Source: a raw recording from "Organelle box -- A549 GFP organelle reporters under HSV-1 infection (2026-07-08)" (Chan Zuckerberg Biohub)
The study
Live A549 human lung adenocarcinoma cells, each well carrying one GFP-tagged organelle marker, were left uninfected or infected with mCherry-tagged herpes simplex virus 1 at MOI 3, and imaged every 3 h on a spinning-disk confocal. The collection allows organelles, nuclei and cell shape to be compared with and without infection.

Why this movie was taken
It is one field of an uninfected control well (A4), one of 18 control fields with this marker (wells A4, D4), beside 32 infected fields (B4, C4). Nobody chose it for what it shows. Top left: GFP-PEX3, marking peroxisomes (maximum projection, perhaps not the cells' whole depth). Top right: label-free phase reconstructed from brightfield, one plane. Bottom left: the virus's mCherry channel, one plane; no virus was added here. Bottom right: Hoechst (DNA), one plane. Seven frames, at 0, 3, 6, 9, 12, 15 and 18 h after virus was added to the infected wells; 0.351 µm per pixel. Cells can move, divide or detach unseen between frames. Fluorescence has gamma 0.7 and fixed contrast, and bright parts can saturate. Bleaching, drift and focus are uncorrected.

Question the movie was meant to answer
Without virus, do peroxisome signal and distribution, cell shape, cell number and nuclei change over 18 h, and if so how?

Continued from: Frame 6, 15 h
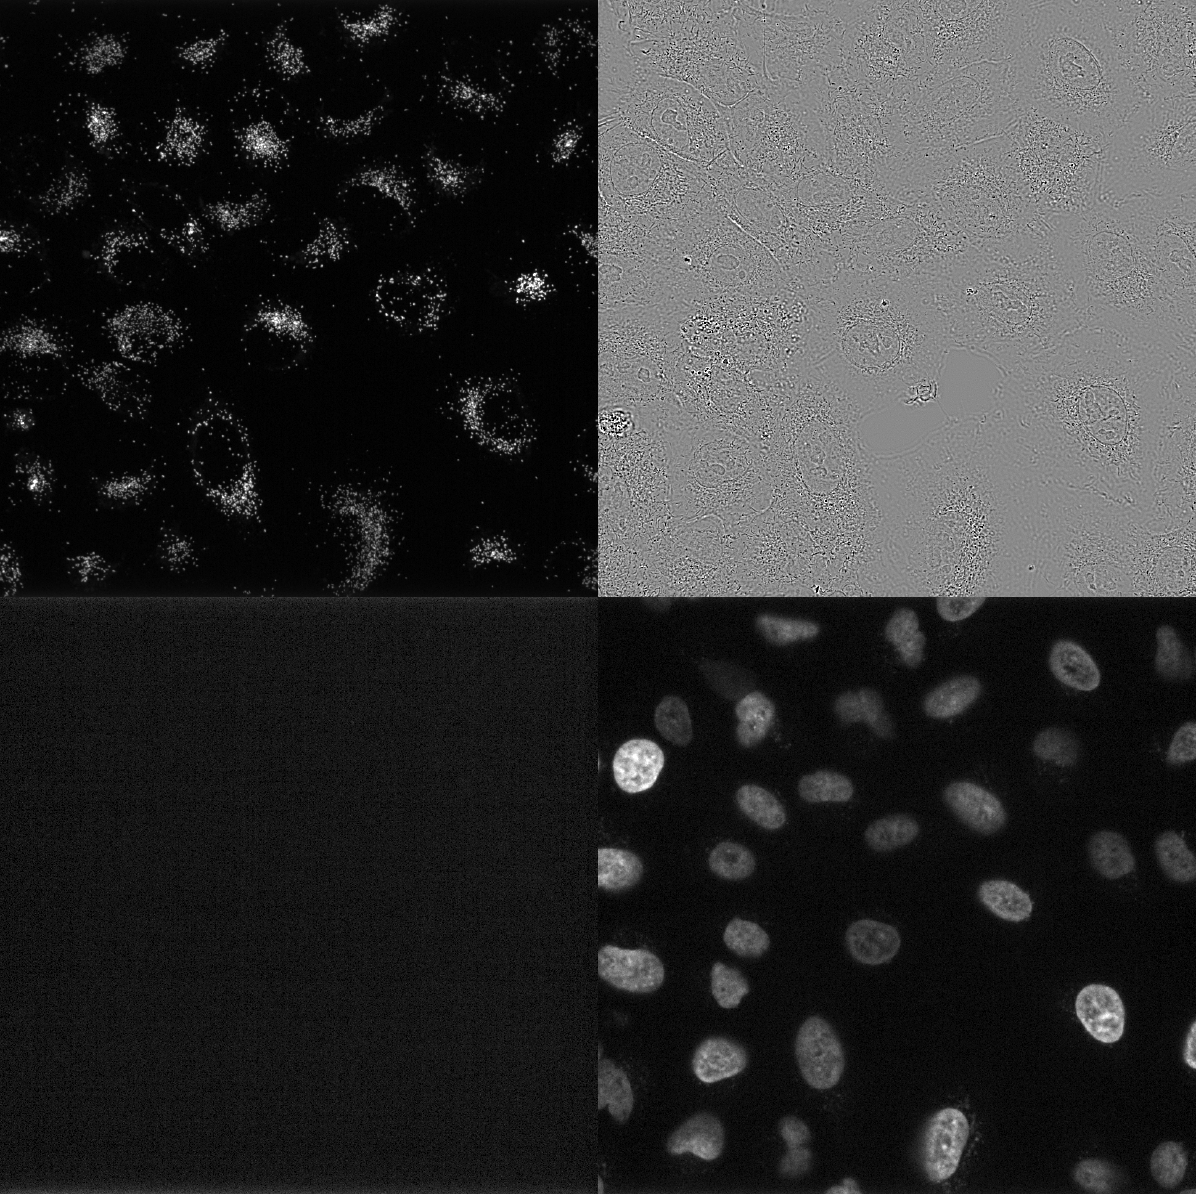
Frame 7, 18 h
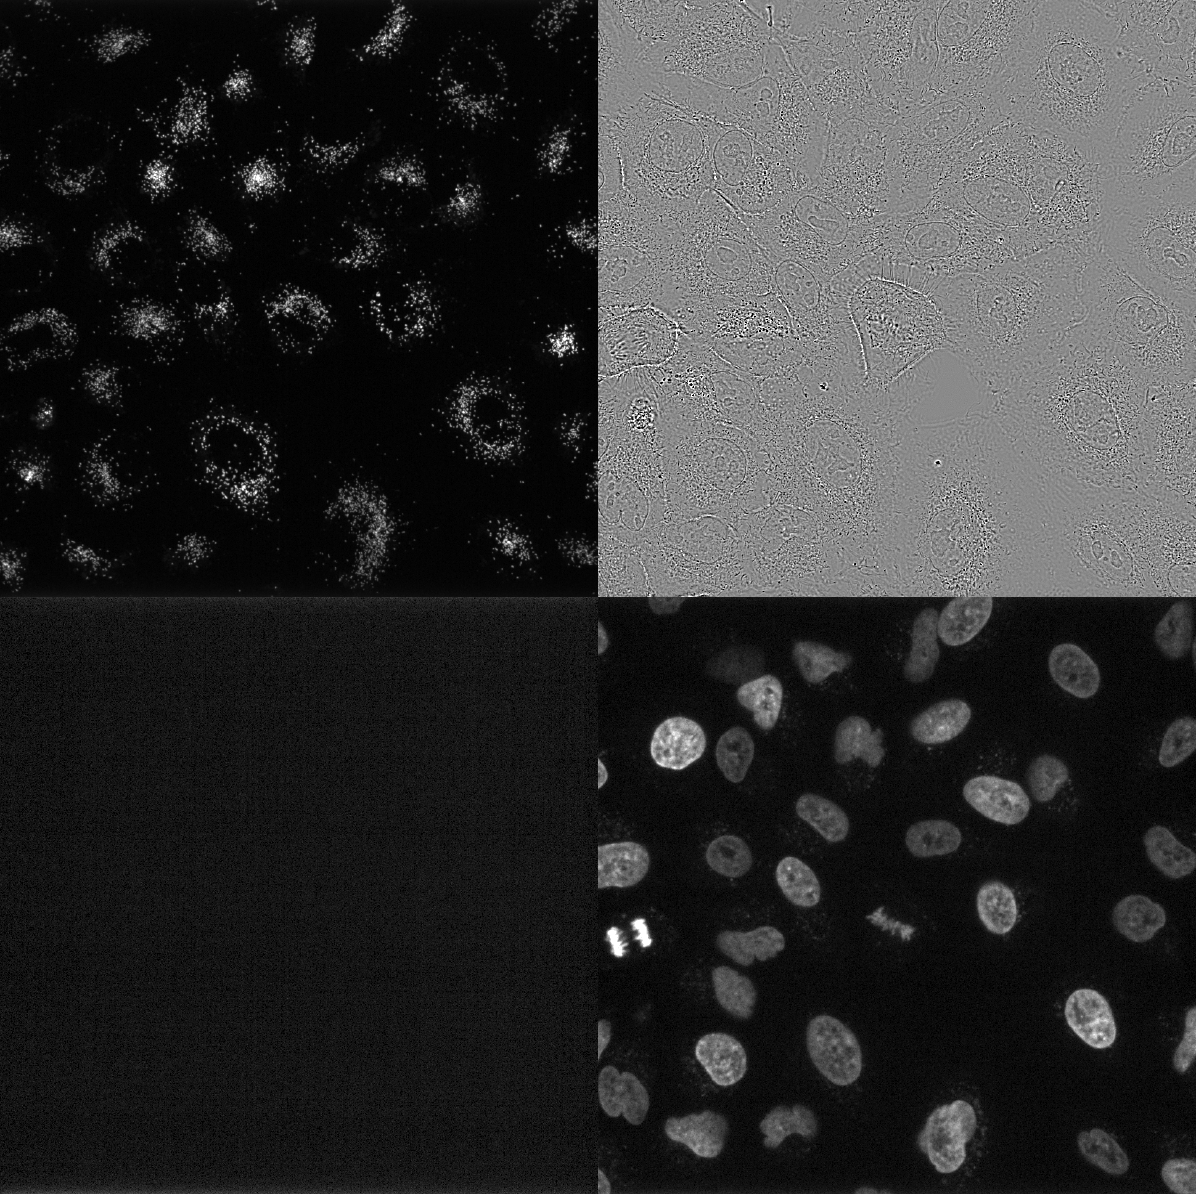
Two cells are now caught dividing, direct evidence that this uninfected culture is still cycling at 18 h. At the left edge, a cell whose large interphase nucleus was intact at 15 h is in anaphase, its two compact chromosome sets about 10 µm apart as the spindle separates them. The central cell has formed a ragged metaphase plate, and its margin has pulled in, leaving retraction fibres. Both keep peroxisomes outside the chromosome region. In the central cell they have loosened from the cap, but about nine-tenths of the signal still lies on one side of the plate, the side the cap occupied. In other cells peroxisomes gather at both spindle poles (PMC6664238); here, if nothing moves before the split, one daughter would inherit most of them, in line with the unequal pairs at 15 h.

The small granular body still lacks a clear nucleus or condensed chromosomes, so a corpse, fragment or engulfed cell is likelier than an intact cell. Neighbours nearly close the last gap. I count about 42 cells including edge slivers, so division and migration both raise density, while peroxisomes stay punctate with no clear overall signal change and mCherry stays at background.

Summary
A549 cells crawl, spread and divide until they meet, while PEX3-marked peroxisomes sit mostly around the nucleus, probably placed by microtubules, along which they move in other mammalian cells (PMC5888202), and pass to both daughters at division, often unequally. From 0 to 6 h, loosely grouped cells advanced into open space; by 9–12 h they had joined into a sheet, and by 18 h one small gap remained. One cell was in mitosis at 3 h, with two probable daughters at 6 h holding similar peroxisome signal. Two more cells probably divided unseen between 12 and 15 h, with daughters differing two- to threefold. At 18 h one cell was in anaphase and another in metaphase, both with peroxisomes outside the chromosomes; in the metaphase cell about nine-tenths of the signal lay on one side of the plate. A round, granular cell at 0 h flattened by 9 h, so it was alive. The mCherry channel stayed at background throughout.

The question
The movie answers partly. Visible cells rose from about 23 at 0 h to 32 at 9 h and 42 at 18 h, including edge slivers, through both division and migration whose shares cannot be separated. Cells changed from loosely grouped, with ruffled margins, to a nearly closed sheet; clearly open area fell from about 37% of the field at 0 h to 6% at 9 h and under 1% at 18 h. Peroxisomes stayed punctate, but switched between crescents, rings and caps in single cells (0, 3, 6, 15 h) and lay outside the chromosomes in mitosis (3, 18 h). Total GFP rose about 70%, roughly in step with cell number, so signal per cell shows no clear trend; single puncta dimmed by about a fifth, mostly by 6 h and as in two other control fields, probably from bleaching or dilution. Total GFP also did not fall in those two fields, whereas it halved in one infected field. Most nuclei remained in interphase, though several were indented or lobed. A few fields cannot represent all controls.

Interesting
1. A granular body about 10 µm across, with a peroxisome cluster but no clear nucleus, lies at the left from 0 to 9 h and again at 15 and 18 h. It is out of view at 12 h, so it is probably but not certainly one object. It could be an engulfed cell, a corpse or an anucleate fragment. Z-stacks with membrane, lysosome and viability dyes would tell.

2. Peroxisomes may be shared unequally. Two probable daughter pairs differ two- to threefold at 15 h, and the metaphase cell at 18 h holds most of its peroxisomes on one side of the plate, where a cap sat 3 h earlier. The interphase position may bias inheritance. The asymmetry is clear; its fate is a guess, because the movie ends. Imaging every few minutes through division with a microtubule marker would test it.

3. Some cells have unusually coarse peroxisomes while neighbours' are fine (centre, 0–9 h; right, 9–18 h). This could reflect impaired fission, clustering or excess GFP-PEX3; in yeast, high Pex3 clusters peroxisomes (PMC12238565). The cause is a guess. Super-resolution imaging of endogenous PMP70 or PEX14, compared with GFP level and DRP1 recruitment, would test it.

